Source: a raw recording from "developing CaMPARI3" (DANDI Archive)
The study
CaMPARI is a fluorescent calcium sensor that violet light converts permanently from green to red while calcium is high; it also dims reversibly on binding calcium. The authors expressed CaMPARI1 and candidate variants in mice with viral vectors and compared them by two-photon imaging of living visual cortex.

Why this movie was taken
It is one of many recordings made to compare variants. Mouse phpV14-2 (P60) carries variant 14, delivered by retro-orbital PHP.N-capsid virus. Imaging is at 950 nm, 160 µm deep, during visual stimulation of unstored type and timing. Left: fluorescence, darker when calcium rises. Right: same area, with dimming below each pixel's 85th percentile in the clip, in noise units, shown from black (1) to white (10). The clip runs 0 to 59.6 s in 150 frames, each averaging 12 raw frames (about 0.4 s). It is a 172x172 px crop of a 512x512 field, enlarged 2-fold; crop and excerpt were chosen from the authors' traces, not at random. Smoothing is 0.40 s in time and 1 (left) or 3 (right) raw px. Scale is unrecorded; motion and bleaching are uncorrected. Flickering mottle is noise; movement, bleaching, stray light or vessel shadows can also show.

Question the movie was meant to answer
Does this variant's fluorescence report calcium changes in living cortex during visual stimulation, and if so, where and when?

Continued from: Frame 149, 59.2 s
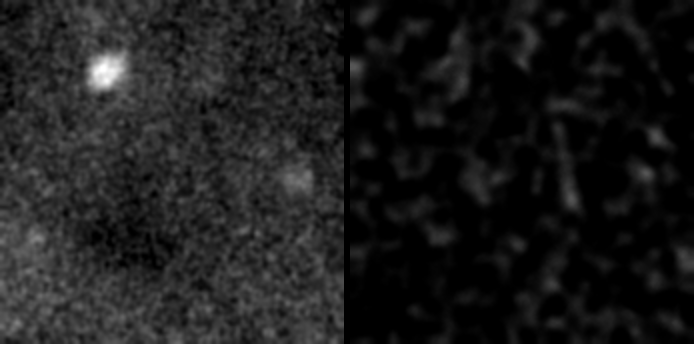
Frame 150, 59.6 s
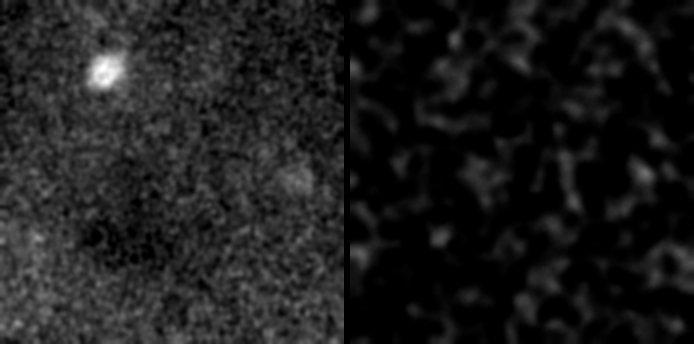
The fainter neuron is at its dimmest just as the clip ends, in its strongest candidate calcium rise. Dimming over its soma, present since 58.4 s, is now the field's strongest spot, and the cell has lost over a quarter of its brightness above the tissue since about 56.8 s. A few spikes could do this, but mottle widens across the tissue, the last frame is noisier, and this soma has dipped and sharpened again several times, including at 22.4 to 23.2 s with the whole field, so defocus is at least as likely. Recovery cannot be tested.

The strongly expressing neuron keeps a faint, patchy dimming over its soma, no deeper than in the preceding second, and its centre looks slightly less bright. Lingering calcium is possible, but with the cell's slow fading it cannot revive the candidate of 56 to 58 s. The strand between the cells shortens and breaks at one end; smoothing links neighbouring frames, so its survival is poor evidence for a dendrite.

Overall, the variant gives one plausible somatic transient, at 23 to 25 s, but no demonstrated visual response. Sparse firing, weak sensitivity or an ineffective stimulus could each explain that.

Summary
Neurons in upper visual cortex carry CaMPARI variant 14. Spikes open voltage-gated calcium channels; calcium-bound sensor dims, then brightens as pumps and exchangers clear the calcium. Without violet light this cycle should be reversible.

Both recognisable labelled cells are probably neuronal somata. The strongly expressing one gave the best candidate rise. After drifting down from about 18 s, it dimmed across its whole soma from 22.8 s, was lowest at 24.0 to 24.4 s, about 14% below its level at 17 s, and recovered by about 25.6 s. Weaker whole-soma dips came at 32.4 to 32.8, 38.0 to 38.8, 53.6 to 54.0 and from 56.4 s on; many other dips were one-sided and fit slight displacement. The cell also faded by nearly a tenth over the minute, which exaggerates its late dips.

The fainter neuron dimmed across much of its soma for one or two seconds several times, chiefly at 22.4 to 23.2, 43.2 to 43.6, 46.4 to 46.8 and from 58.4 s to the end, often as its outline blurred.

Weak dips across the neuropil, such as at 6.8, 12.8, 22.8, 38.0 and, deepest, 54 to 55 s, could be shared synaptic input, but brightness or focus fluctuations explain them equally well.

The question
The movie answers this only partly, and weakly. It suggests that variant 14 may report a somatic calcium rise in living cortex. The strongly expressing neuron, the fainter soma and the neuropil all dim together at 22.4 to 23.2 s; the bright cell then stays at its lowest through 24.4 s while the others recover, and regains its brightness in place by 25.6 to 26.4 s. That dimming is stronger than any equally large patch of unlabelled tissue reaches, and the cell barely moves sideways, but a change of depth is not excluded. Its size resembles the median grating response of about 10% reported for CaMPARI1 in mouse visual cortex (PMC9871923). It is small beside other clips of this variant: a soma at 100 µm in the same mouse darkens in place to about half its brightness for seconds at a time, and one in another mouse to about a fifth. Large darkening of single somata is therefore possible with this sensor, and this field shows little of it. Because stimulus times are missing, no event can be linked to vision, and the quiet periods cannot be counted as failures. One short clip cannot measure the variant's sensitivity.

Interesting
1. The strongly expressing neuron's candidate rise lasted about three seconds, with a fall slower than its recovery. A spike run that accumulates calcium could give that; a single burst read out by a slowly unbinding sensor, as the original CaMPARI is (PMC6202339), should do the opposite, and a focus drift could mimic it. Confidence is low to moderate for calcium and low for cause. Simultaneous cell-attached recording, with a calcium-insensitive marker to correct for movement, would test both.

2. The two labelled cells differ greatly in brightness, and both dim at 22.4 to 23.2 s, but only the brighter stays dim after the field recovers. Different sensor dose, depth or resting calcium could explain the brightness; shared drive followed by extra firing in one cell, or unequal focus changes, could explain the timing. The differences are clear, their causes uncertain. Focal stacks, a co-expressed reference protein and more cells would separate these.

3. Weak dimming recurred across the neuropil, in all quarters of the field at once and without following resolved processes. Shared synaptic drive or brain state could cause it, as could blood flow, movement or small changes in overall brightness. Confidence in a neural cause is low. Motion-corrected trials with local field potential, a vascular dye and a calcium-insensitive control would test it.

